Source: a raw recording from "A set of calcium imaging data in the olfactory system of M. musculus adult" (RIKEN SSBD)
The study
In vivo two-photon GCaMP imaging of the adult mouse olfactory system (sensory neuron cell bodies, their axon terminals in glomeruli, mitral/tufted cells), comparing activity during nasal airflow and during odors at several dilutions.

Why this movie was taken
It is one recording of many, a narrow strip scanned at about 28 Hz to follow single sniff cycles. The mouse is tracheotomized, with artificial sniffing (inferred, one cycle per 0.6 s). GCaMP3 reports calcium in mitral/tufted cells (dendrites in glomeruli, inferred). Odor: valeraldehyde 1:100 (inferred from the label) for 12 s; onset near 55 s is inferred, not recorded. Both panels show the same 294 x 24 µm strip, 0.66 µm per pixel. Top: fluorescence in gray. Bottom: dF/F against the mean of 48-53 s; black no change, red +30%, yellow +80%, white +150% or more, blue -25%, cyan -50%. Frames are 0.092 s apart, each the mean of 3 scans, covering 48.0-75.9 s of an 81 s recording. The dF/F is blurred (4 µm), detector offset is not subtracted, and motion and bleaching are uncorrected.

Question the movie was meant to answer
Does fluorescence in this strip change around the odor exposure, and if so where, when and in which direction?

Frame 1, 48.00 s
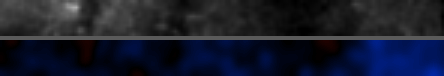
Mitral and tufted cells, the olfactory bulb's output neurons, probably send the GCaMP3-filled dendrites in this strip into glomeruli. In each glomerulus, axons of sensory neurons sharing one odorant receptor release glutamate onto these dendrites, while periglomerular and other local interneurons inhibit them. Depolarization admits calcium through voltage-gated channels and NMDA receptors, and GCaMP3 brightens. Odor can therefore raise the signal where excitation wins, or lower it where inhibition cuts ongoing activity. Airflow alone can also drive sensory neurons, partly through their mechanical sensitivity, so artificial sniffing may impose a rhythm before any odor arrives. The experiment asks how valeraldehyde changes that activity.

The neurons are now in their pre-odor state, about 7 s before the inferred onset. Resting fluorescence is patchy, with dimmer gaps that may be vessels or sparsely labelled tissue, and one compact bright spot, perhaps a dendrite or cell body. Most of the neuropil sits near or slightly below its baseline mean, but a broad territory at one end is clearly lower, by about 10% on average and up to 15% in places. Because this moment belongs to the baseline window, that region's signal must rise above its mean later in the window. A trough between sniff-driven calcium rises would fit, but one frame cannot separate that from slow drift or tissue movement.

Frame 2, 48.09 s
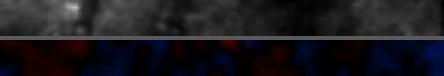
The neurons across much of the strip gain fluorescence within 0.09 s, still well before the inferred odor onset. The territory that was about 10% below its baseline mean recovers most of that deficit, to within about 3%, while neuropil at the opposite end moves slightly above its mean and the stretches between remain mixed. Slow drift or bleaching is now a poor explanation for the low territory, because neither would reverse this fast.

A sniff-driven calcium rise is possible: airflow could excite sensory axons in several glomeruli together, depolarizing mitral and tufted dendrites, and GCaMP3 can begin to brighten within about a tenth of a second. However, a small axial movement of the brain, also paced by pulse or breathing, could brighten separate regions together, and changes of a few percent elsewhere are within likely noise. Return of the same pattern every 0.6 s, or about 6-7 frames, would support sniff locking, though movement at that pace would still need excluding.

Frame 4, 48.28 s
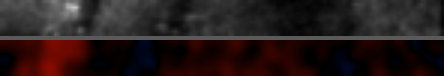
Mitral and tufted dendrites beside the compact bright structure probably take in calcium as excitation builds in their glomerulus, still without odor. Their GCaMP3 signal climbs in two successive steps, from a few percent above the baseline mean to roughly 10%, then about 15%. The rise stops near the dark gap, and the neuropil just beyond it stays near or slightly below baseline. Elsewhere the strip gains only a few percent, and the end territory that began low has largely returned to its mean.

This uneven rise fits airflow driving some glomeruli more than others, since sensory axons with different receptors differ in their mechanical sensitivity. The bright structure shows no clear sideways shift, which weakens lateral movement as the cause, but a small change in focal depth could still affect regions unequally. The climb has now lasted about 0.28 s, roughly half the inferred sniff cycle, so a sniff-locked signal should soon fall.

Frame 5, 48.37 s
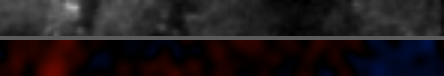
Mitral and tufted dendrites beside the compact bright structure lose GCaMP3 signal in one step, from about 11-14% above baseline to roughly 6-8%, still without odor. At the far end, the territory that began low slips back from near its mean to about 3% below it, while the middle stretches stay mixed. The fall arrives when a sniff-driven signal should turn down, as excitation from sensory axons wanes and local interneurons curb release and firing.

The speed alone does not exclude calcium. GCaMP3 is slow beside newer variants, but at body temperature it can lose half its signal in roughly 0.13 s after calcium falls, and it decays over about 0.2 s in beating heart cells [PMC4630588]. Losing nearly half of a small rise in 0.09 s is at the quick end of that range, so photon noise or a slight change in focal depth may add to it. The bright structures do not shift clearly sideways. If the far end troughs near 48.6 s, that would fit the 0.6 s cycle, whether calcium or movement drives it.

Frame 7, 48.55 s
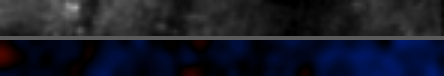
Mitral and tufted dendrites along most of the strip return to a low-calcium phase, or the tissue leaves the focal plane, still well before odor. The far-end territory drops first, from about 3% to 8% below its mean by 48.46 s, then stays near 7% below as a smaller deficit extends into neighbouring neuropil. Dendrites beside the compact bright structure lose the rest of their earlier rise, and the middle stretches slip to a few percent below baseline.

The low phase returns about 0.5-0.6 s after the first, close to the trough I predicted, so a sniff-paced rhythm gains support, though one cycle could be coincidence. Between airflow pulses, sensory axons would release less glutamate and dendrites would extrude calcium. The fall is shared across regions, so breathing-paced axial movement remains a possible alternative. A small patch at the near end brightens in one frame only, too brief to call a response.

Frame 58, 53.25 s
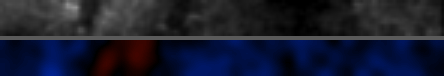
Mitral and tufted dendrites keep cycling around the same resting level, with no sustained gain or loss of GCaMP3 signal before the inferred odor onset. The far-end territory climbs from about 10% below its mean at 52.70 s to about 7% above at 52.97 s, then falls below it again by 53.25 s. Its early deficit was therefore the trough of a repeating swing. Over the cycles so far, the far end, the dendrites beside the bright structure and the neuropil beyond the second dark gap all share a period close to 0.6 s, which ties the swing to artificial sniffing.

Neuropil just past the first dark gap is about 5% above baseline while most of the strip is 5-7% below. It has shown no consistent 0.6 s rhythm so far, so this is better read as weak coupling to airflow, plus noise, than as a true phase difference. Its glomerulus may receive sensory axons with little mechanical sensitivity. The rhythmic territories hardly move sideways with the cycle. A breathing-paced change in focal depth remains possible, but it should also have modulated the neuropil that stays flat. Odor effects must exceed this swing.

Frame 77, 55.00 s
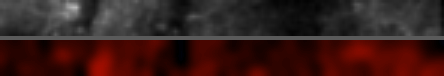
Mitral and tufted dendrites may be receiving their first odor-driven excitation, because they gain GCaMP3 signal when their rhythm should be near its trough. The far end climbs from about 7% below its mean at 54.54 s to 7% above at 54.81 s, then begins to fall. By 55.00 s, when the airflow rhythm should be at its lowest, most of the strip instead sits 5-11% above baseline, with patches of 15-20% just past the first dark gap.

That neuropil past the gap has barely followed the earlier sniffs. Now it rises with the rest, and by more than most of them.

Valeraldehyde at this strength could recruit many glomeruli, but a strip-wide jump in one 0.09 s step, no larger than earlier swings, could equally be focal movement. An odor response should keep growing and outlast the next trough.

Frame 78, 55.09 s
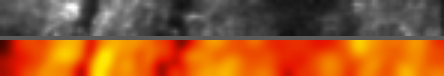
Mitral and tufted dendrites across nearly the whole strip now take in calcium at once, probably as valeraldehyde drives glutamate release from sensory axons onto them. Their GCaMP3 signal jumps from 5-11% above baseline to roughly 50-60% in the labelled territories in 0.09 s, several times any pre-odor swing. The brightest neuropil, just past the dark gap beside the compact structure, reaches 70-80%, while the broad dim stretch and the second gap reach only about 30-35% and the near-end corner about 20%.

Structures keep their places, so movement alone is now an unlikely cause, and the step at 55.00 s was probably the start of this response. Stray light would raise dim areas most in relative terms, yet they gain least. Such breadth fits a strong odor recruiting several glomeruli, though out-of-focus dendrites may contribute. The rise is steep for GCaMP3, suggesting near-synchronous input. Neuropil between the gaps, which had barely followed airflow, now rises with its neighbours; whether excitation persists between sniffs remains open.

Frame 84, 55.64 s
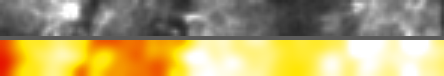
Mitral and tufted dendrites now split into a sustained and a transient response, so valeraldehyde probably drives neighbouring glomeruli differently. By 55.18 s their GCaMP3 signal is 85-100% above baseline across much of the strip. Beyond the second dark gap it keeps climbing to about 130%, and at the far end to about 140%, by 55.46 s, then holds. Dendrites around the compact bright structure level off near 100-110%.

Neuropil between the two gaps, among the first to rise, instead peaks by 55.18 s and falls to about 50-55% by 55.55 s, with a slight rebound at 55.64 s. Periglomerular or other local inhibition arriving after the first excitation could cut it short, as could weaker sensory input. Its fall while its neighbours stay high argues against a uniform optical change.

Elsewhere the signal outlasts the expected trough, as an odor response should, though slow GCaMP3 decay could bridge it. The broad dim stretch, slower at first, now reaches about 90-100%; out-of-focus dendrites may contribute there.

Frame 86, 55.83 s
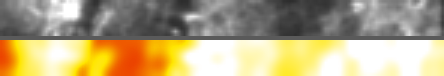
Mitral and tufted dendrites in the sustained territories take in more calcium, probably because the next odor-laden sniff excites them before the first response has decayed. Around the compact bright structure, GCaMP3 signal climbs from about 100-110% to 120-140% above baseline, with most of the gain by 55.73 s. Beyond the second gap more neuropil passes 150%, where the display saturates and hides further growth, and the broad dim stretch rises from about 93% to 110%. This renewed rise comes about 0.6 s after the first, so slow GCaMP3 decay alone no longer explains the persistence.

Neuropil between the gaps does the opposite: its slight rebound at 55.64 s fails, and its core slips to about 48%, though a slanted process within it holds at 70-80%. Local inhibition that outlasts the first sniff, or weaker or adapting sensory input, could keep this territory from summating. Its structures stay in place, so sideways movement is an unlikely cause. One renewed rise cannot yet establish sniff locking.

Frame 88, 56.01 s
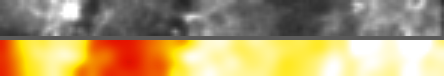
Mitral and tufted dendrites along most of the strip now lose calcium, probably because excitation from the last sniff is waning before the next arrives. Just beyond the second gap, GCaMP3 signal falls from above 150% in places to roughly 110-140% over baseline, and around the compact bright structure it eases to about 110-130%. The far end declines least visibly, though patches still at the display limit may hide a fall.

Neuropil between the gaps sinks further, its core to about 35-40%. The slanted process there, which had held near 80%, now joins the fall to roughly 50-60%, so its resistance was only a delay. It dims without moving sideways, and the fall over about 0.2 s is compatible with GCaMP3 decay once input drops or inhibition takes over, although a focal shift could add to it.

Sniff-paced excitation predicts a new rise near 56.3 s; continued decline would instead suggest adaptation or lasting inhibition.

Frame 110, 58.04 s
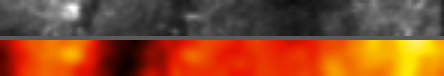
Mitral and tufted dendrites keep answering the inferred sniff rhythm, but on a falling calcium level, although valeraldehyde is presumably still flowing. Around the compact bright structure, GCaMP3 signal climbs to about 80-85% above baseline at 57.58-57.67 s, then sinks to about 50% by 58.04 s. Just beyond the second gap it falls from about 70-80% to 35-45%. Even these peaks lie well below the 110-140% of 56.01 s, while the far end stays strongest.

The rise fits the 0.6 s spacing from odor onset, so sniff pacing and decline coexist. Adapting sensory neurons, presynaptic inhibition of their axon terminals, or local interneurons could each weaken the drive. In other mice, habituation of glomerular responses over a 30 s odor was traced mainly to the sensory periphery [PMC4585128]. Each swing is now about 20% of total fluorescence, roughly twice the pre-odor one, so a constant focal wobble that merely scales with brightness would not explain it.

Neuropil between the gaps has nearly finished its transient: its core falls to roughly 0-10% above baseline and barely follows this sniff. Without a clear drop below baseline, lost input explains it as well as inhibition.

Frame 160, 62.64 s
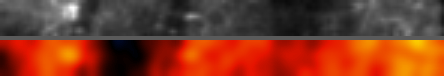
Mitral and tufted dendrites settle into a lower, strongly rhythmic state, probably because each odor-laden sniff still excites them while sensory adaptation or inhibition has worn down the sustained component. Around the compact bright structure, GCaMP3 signal now cycles between about 30% and 60% above baseline, down from about 50% to 85% at 57.6 s, so peak and trough have sunk together and the swing is only slightly smaller. Just beyond the second gap peaks drop to about 50%, with troughs near 15-20%. The far end loses more, from about 105% to 55% at its highest, and follows each sniff less deeply.

The rise begins near 62.3 s, twelve 0.6 s cycles after the odor-driven jump, and takes 0.1-0.2 s, while the fall is slower, as expected for GCaMP3. Each swing near the bright structure is still about 20% of total fluorescence, as it was at 57.6 s, so the phasic drive is preserved while the tonic part runs down.

Neuropil between the gaps hovers between baseline and about 5% above, with only small patches slightly below, so this trial gives no sign of inhibition there below rest.

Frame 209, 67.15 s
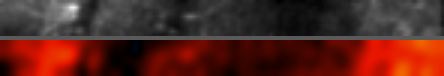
Mitral and tufted dendrites change course at the expected end of valeraldehyde: the middle territories miss a sniff while both ends brighten. Until about 66.7 s the rhythm continued on a sinking base. Around the compact bright structure, peaks fell from about 60% to 48% above baseline and troughs from about 30% to 15-20%. Beyond the second gap peaks eased to about 40%. The far end lost most, from 55% to 30% at its peaks and to about 15% in its troughs. Because this loss precedes 67 s, odor removal alone cannot explain it; adaptation or accumulated inhibition could.

The next rise is due near 67.05 s, the twentieth cycle after the jump. The middle does not make it and sinks to about 10%. The far end instead climbs from about 20% to 34% and the bright-structure dendrites from about 15% to 28%. The middle's drive may have failed as odor left the nose, while the ends are still excited by airflow or freed from inhibition. A delayed sniff in the middle is the alternative.

Neuropil between the gaps stays within a few percent of baseline, so no lasting suppression is established.

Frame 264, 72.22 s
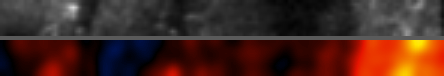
Mitral and tufted dendrites part ways as valeraldehyde ends, and the far end gives an offset response. Its GCaMP3 signal, worn down to about 15-20% above baseline before 67 s, rises within about 0.8 s to 56% by 67.89 s. It is still cycling between about 35% and 59% around 72 s, with patches near 80-90%. Dendrites around the compact bright structure rebound too, to 47% near 68.3 s, then fade to peaks near 22%. The middle loses its odor response within about 0.5 s and afterwards swings only weakly, between about baseline and 15%.

This rise begins as the middle falls, so lingering odor explains it poorly. Release from inhibition built up during the odor would fit, as would cells that respond to a drop in concentration, which occur among mitral and tufted cells in other mice [PMC6397952]. The far end's fine pattern changes at the same moment while the middle's does not, as if different processes had become active. Some local focal shift cannot be excluded, but the same territory also turns upward after odor in three repeats of this trial, which slow drift would not produce on cue.

The far end still follows the rhythm, peaking 0.1-0.2 s after the bright-structure dendrites. Neuropil between the gaps averages only 1-3% below baseline, too little to establish inhibition.

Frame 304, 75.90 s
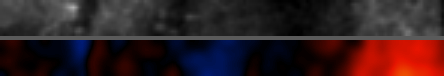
Mitral and tufted dendrites in most territories are back to their pre-odor state about 9 s after valeraldehyde should have ended, while the far end stays elevated. Around the compact bright structure, GCaMP3 signal swings between slightly below baseline and about 10% above, as before odor. Beyond the second gap, it rises from about 6% below baseline to just above it, then sinks again, much like a pre-odor trough, so this is not clear after-inhibition.

The far end still cycles between about 27-30% and 47-54% above baseline, slightly lower than at 72 s, so its offset response has begun to fade but outlasts the others by seconds. Slow disinhibition remains the more likely reason, with focal drift a possible contributor. Its peaks now fall within 0.1 s of those near the bright structure, so the earlier lag was not a stable timing difference.

Neuropil between the gaps returns to a few percent above baseline, which bleaching would not produce, though the change is small. Opposite changes across the first gap's edges suggest slight tissue displacement.

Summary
Mitral and tufted dendrites take in calcium when sensory axons excite them in glomeruli, while local interneurons limit that drive; GCaMP3 reports the balance. From 48 to 54.9 s most territories swing within about 10% of rest at the 0.6 s sniff pace. Neuropil between the two dark gaps shows no such rhythm, and sideways movement at that pace is below 0.1 µm. Near 55.0 s nearly the whole strip brightens, reaching about 100-140% above baseline in most territories by 55.6 s. Neuropil between the gaps peaks early, near 70%, and is within 10% of baseline by 58.04 s. Elsewhere the sustained signal declines, probably through adaptation or inhibition, while sniff-paced swings continue. In the middle beyond the second gap they last until about 66.7 s, then collapse to baseline by about 67.5 s. As they do, the far end rises again, from 15-20% to about 55% by 67.9 s, and dendrites near the bright structure rebound briefly. By 75.90 s most territories are near rest, but the far end still cycles between about 27% and 50%.

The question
Yes: fluorescence rises across nearly the whole strip from about 55.0 s, unmistakably at 55.09 s, and far exceeds the pre-odor swings. It is strongest beyond the second gap and at the far end, weaker between the gaps and weakest at the near-end corner. A second change, an upward one at both ends, begins near 67.1 s, while the middle falls. In this trial nothing falls convincingly and lastingly below baseline. Three repeats of the same field start at 54.9-55.2 s and lose the middle response near 67 s, which supports a timed 12 s stimulus. In two of them, neuropil between the gaps does sit about 7-11% below baseline late in the odor. Attribution to valeraldehyde itself remains inferred, since stimulus times are not recorded and I saw no blank trial.

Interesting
Neuropil between the gaps responds briefly while its neighbours persist, and does so in all four trials. In the three repeats it also gains strong activity several seconds after odor, which hardly appears here. Local inhibition or rapidly adapting input could explain this. I am sure of the difference, unsure of its cause. Imaging of sensory terminals and local GABA receptor blockade could separate these explanations.

The sustained part of the middle response runs down, while each sniff's swing settles at about 25-30% of baseline from 59 s on. The swings do not deepen; they stand out because the tonic level falls. Odor-phase peaks also come about 0.1 s earlier in the cycle than airflow peaks, which a fixed movement artifact would not do. I am confident in the pattern and fairly confident in a neural origin. Varying sniff rate and imaging a calcium-insensitive fluorophore would test it.

The far end's rise at odor end is an offset response, smaller and briefer in the later repeats but present in each. Release from inhibition, or cells that report falling concentration, could cause it; lingering odor fits poorly. My confidence that it is neural is moderate, because axial focus was not measured. Blank trials, measured odor concentration and volumetric imaging would help.

